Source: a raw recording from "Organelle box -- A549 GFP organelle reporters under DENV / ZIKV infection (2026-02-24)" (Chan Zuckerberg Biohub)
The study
Live human lung adenocarcinoma cells (A549), each well carrying one GFP-tagged organelle marker, were imaged in 3D on a spinning-disk confocal under Dengue virus infection, Zika virus infection, or no infection (two replicate wells). The collection lets organelles be compared between conditions over time.

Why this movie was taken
It is one uninfected control field (well B6) for the peroxisome marker, a reference for the Dengue (C6) and Zika (D6) wells. Left panel: GFP-tagged PEX3, a maximum projection that may not span the cells' whole depth, shown with gamma 0.7 and fixed contrast; the brightest parts can saturate. Right panel: label-free phase of the same field, one plane. Scale 0.352 µm per pixel. There are only 4 frames, at 0, 6, 12 and 18 h after the first frame, so cells can move, divide or detach unseen between them. No virus was added here; in the infected wells filming began a few hours after virus was added. No channel reports infection, and machine-predicted nucleus and membrane channels are not shown. Bleaching, drift and focus were not corrected. Fields of one well may overlap.

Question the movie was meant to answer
Without virus, how are PEX3-marked peroxisomes distributed in the cells, and do they, or the number, shape and arrangement of the cells, change over 18 h?

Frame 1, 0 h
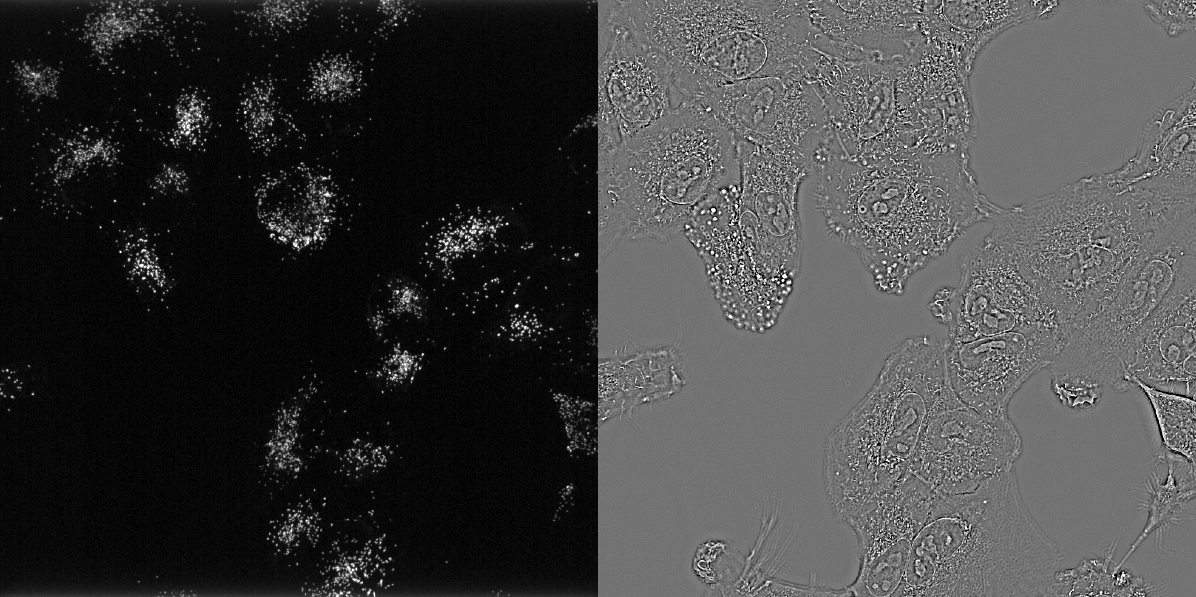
These A549 cells, derived from lung epithelium, carry their peroxisomes as many separate small organelles. PEX3-GFP marks the peroxisomal membrane, where PEX3 normally docks PEX19 as it delivers newly made membrane proteins. Peroxisomes shorten very-long-chain fatty acids, make ether lipids, break down peroxide and host the antiviral adaptor MAVS. In other work, dengue and Zika capsid bound PEX19 and Zika capsid lowered peroxisome number in A549 cells, though mostly not through that binding [PMC8874546]. This virus-free field shows how much the population varies by itself.

At the start, most cells hold their peroxisomes as discrete puncta crowded beside the nucleus and thinning toward the edge, probably because microtubule motors and anchoring keep them near the cell centre. One spread cell instead rings its nucleus with them, densest on one side, and a neighbouring group has only sparse, scattered but fairly bright puncta. This could reflect fewer peroxisomes, different reporter levels or cell depth outside the projection.

The cells form flat, subconfluent islands that leave about a third of the field free to move or divide into. Most show intact interphase nuclei with nucleoli. Two neighbouring cells at a free edge hold large refractile droplets or vacuoles, one packed with them and the ringed cell only at its tip; the PEX3 signal does not outline them. A thick, contracted cell at the field border shows no nuclear outline and has puncta throughout its body, perhaps rounding for mitosis. Smaller contracted fragments, some with fibres still attached to the substrate, suggest retraction or death even without virus.

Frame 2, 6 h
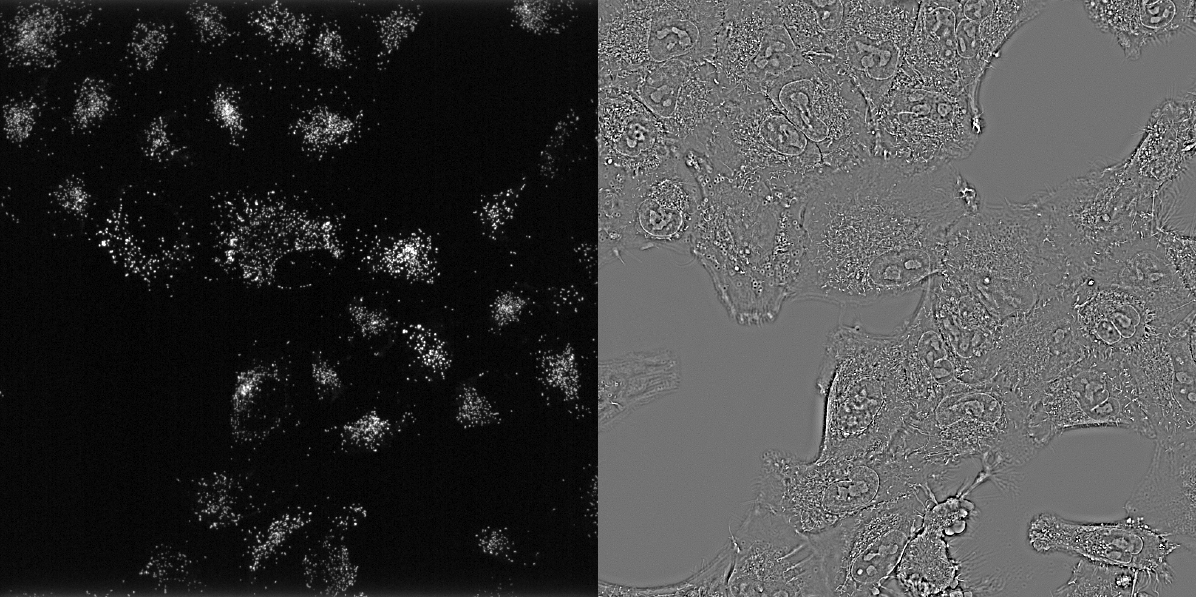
The uninfected culture is still growing and rearranging, and its peroxisome population stays intact. More cells, each with its own PEX3 cluster, now occupy the field. The upper and right-hand islands have joined, while a flat strip at the far edge stays in place, so stage drift is not the main cause. Division and migration probably both contribute. In the lower island a thick, contracted cell with retraction fibres, a blebbing lobe and no visible nucleus holds its peroxisomes as fine puncta throughout the body. That fits mitotic rounding at least as well as death, but no chromosomes are resolved.

Peroxisomes remain discrete puncta, mostly beside the nucleus. In what is probably the earlier ringed cell, now widely spread, they fan out through the cytoplasm on one side of a nucleus that lies about 24 µm from its former place, near the free edge, with a thin row along its far rim. As the cell polarised, the nucleus and the microtubule tracks that carry peroxisomes may have been repositioned. Another cell holds sparse puncta nearly twice as bright as the field's typical ones but no wider, which points to more PEX3-GFP per peroxisome rather than larger organelles.

The droplet-filled cell is still at its site, recognisable by its pointed free edge and bright puncta. It has flattened, its peroxisomes have opened from a compact cluster into an arc beside the nucleus, and its large refractile droplets have given way to smaller ringed vesicles. It may have cleared or redistributed droplets as it spread, although focus also affects how they look.

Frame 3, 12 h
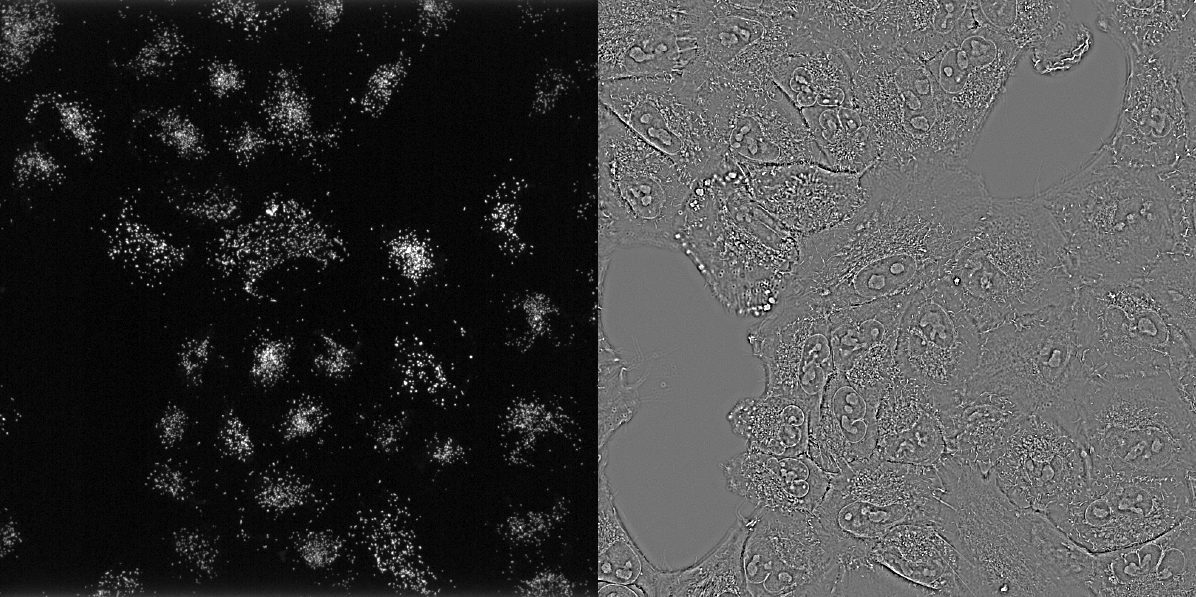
The uninfected cells have proliferated and spread into a nearly continuous sheet, while each keeps a full set of peroxisomes. Separate islands have merged, the lower open area is now filled, and the remaining gaps, about a tenth of the field, have smooth, curved borders. Two small adjacent cells beside the left gap, each with a paired or lobed nucleus and its own PEX3 cluster, may be recent sisters, though migration could also bring cells in; no mitotic figure is clear here.

Crowding has not scattered the peroxisomes: most cells hold compact clusters of PEX3 puncta beside the nucleus. The large spread cell still carries its peroxisomes in a broad fan bordering the nucleus, so this polarised layout lasts for hours. What is probably the same coarse-puncta cell still has sparse, unusually bright peroxisomes of ordinary width, now more spread out. That persistence favours a stable cell-specific state, such as a high PEX3-GFP load on each organelle, over transient clustering.

The spread cell facing the left gap again has bright refractile droplets along its margins, at the place where the droplet-filled cell stood from the start, while its peroxisomes keep their place beside the nucleus. The droplets may have reformed or moved to the edge, or come back into focus. The blebbing cell is no longer seen; flat cells with intact PEX3 clusters now occupy its site, so it may have re-spread or divided as well as detached.

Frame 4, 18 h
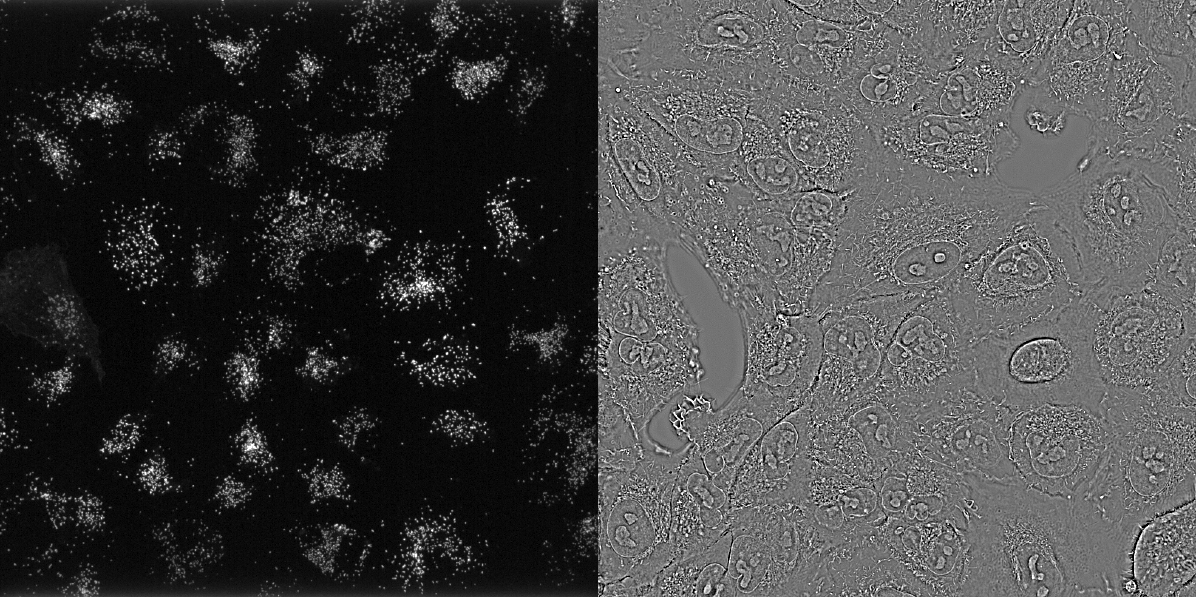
The uninfected cells have nearly closed the sheet, and cells entering the view did much of it: the front on the left side of the left gap advanced roughly 20 to 30 µm while the opposite edge beside it barely moved, leaving a slit. The upper gap has also shrunk. Discrete PEX3-marked peroxisomes persist throughout, so 18 h of growth without virus causes no general peroxisome loss.

Individual layouts still change. In the cell beside the fan cell, the peroxisome cluster has spread outward while keeping a dense core, its median radius rising from about 7.5 to 10 µm. It now lies below and across a relocated nucleus, so nuclear movement may have redrawn it; the cytoplasm is drawn close around that nucleus, which argues against simple flattening. The fan cell keeps its polarity even as its nucleus shifts about 16 µm. At the coarse-puncta site, a sharply outlined oval body about 20 µm long has appeared, and most of the bright puncta now lie over or inside it. It is therefore probably a contracted or rounding cell body, perhaps with a domed nucleus beneath; stress and early division cannot be separated. A thick, sharp-edged cell at the field corner may also be rounding.

One of the cells that moved in beside the slit shows faint diffuse signal throughout its body as well as dim puncta, possibly PEX3-GFP that has not reached peroxisomes, or autofluorescence. Because it came from outside the view, when this began is unknown. The bright droplet margin has gone, while similar puncta remain there, favouring recovery over death. Contracted remnants in both gaps suggest some background loss continues.

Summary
PEX3 sits in the peroxisomal membrane and helps insert new membrane proteins, so its GFP tag maps peroxisomes in these uninfected A549 cells. Cells keep many separate peroxisomes, mostly beside the nucleus, probably through microtubule transport and anchoring.

At 0 h the cells formed islands covering about two thirds of the field. By 6 h islands had joined, and by 12 h the sheet was nearly continuous. By 18 h only a slit and a small upper gap remained, the slit narrowed mainly by cells entering the view. Division, migration and spreading probably all contributed. A contracted cell at 6 h, with retraction fibres and no visible nucleus, may have been in mitosis, but no chromosomes were resolved.

Peroxisomes stayed punctate, but individual layouts changed. One cell's perinuclear ring (0 h) was probably remodelled into a one-sided fan by 6 h, and the fan lasted to 18 h. A cell full of droplets opened its compact cluster as it flattened between 0 and 6 h. A coarse-puncta cell probably kept its pattern from 6 to 18 h, while a compact cluster beside the fan cell loosened between 12 and 18 h. Contracted remnants suggest some background death without virus.

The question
Mostly answered for this field. All four frames show peroxisomes as discrete puncta, usually clustered beside the nucleus, with clear differences between cells. Resolved puncta nearly double as cells accumulate (about 1,300 to 2,500), staying near 50 to 60 per PEX3 cluster. This undercounts crowded organelles, but gives no sign of general loss or clumping. Individual cells do change, most clearly the fan and droplet cells between 0 and 6 h and the fan cell's neighbour between 12 and 18 h.

Cell number and arrangement change strongly: PEX3 clusters in the field rise from about twenty to about forty, islands become a sheet, and cells pack more closely. Two other uninfected fields, one from each replicate well, also close up and keep about 40 to 56 resolved puncta per cluster. Six-hour gaps make identities uncertain, and the projection may miss depth. The puncta count was not shown to detect a known loss: one dengue and one Zika field gave similar values. A modest change, or what infection does, remains open.

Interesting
1. The fan cell keeps its peroxisomes on one side of the nucleus at 12 and 18 h, as neighbours close its free edge. Its polarity may outlast the edge cue, held by the centrosome and microtubules. Moderately confident; image centrosomes and microtubules every few minutes, then briefly depolymerise microtubules.

2. One cell holds sparse puncta about twice as bright as the field's typical ones, but no wider at this resolution, from 6 to 18 h. It ends as a sharply outlined oval body with most puncta over or inside it, probably a contracted or rounding cell. High PEX3-GFP per peroxisome is the simplest cause; slow fission with sub-resolution enlargement is possible. The pattern is fairly certain, its cause and any link to rounding are not. Test with endogenous PMP70 staining, super-resolution and a DNA dye.

3. Refractile droplets fill an edge cell at 0 h, shrink to ringed vesicles at 6 h, line its margins again at 12 h, and are largely gone at 18 h. Its outline and bright PEX3 puncta remain at the same site throughout, so this is probably one cell cycling its lipid droplets or vacuoles, although focus may contribute. Moderate confidence in identity, low in cause; track densely in several planes with lipid-droplet and endosome dyes.

4. One cell that moved in by 18 h has diffuse signal through its whole body. In other cells, high PEX3-GFP expression also labelled mitochondria [PMC4172262], so imperfect targeting is possible, but the haze shows no mitochondrial pattern and autofluorescence is not excluded. An untagged control and a mitochondrial dye would tell.

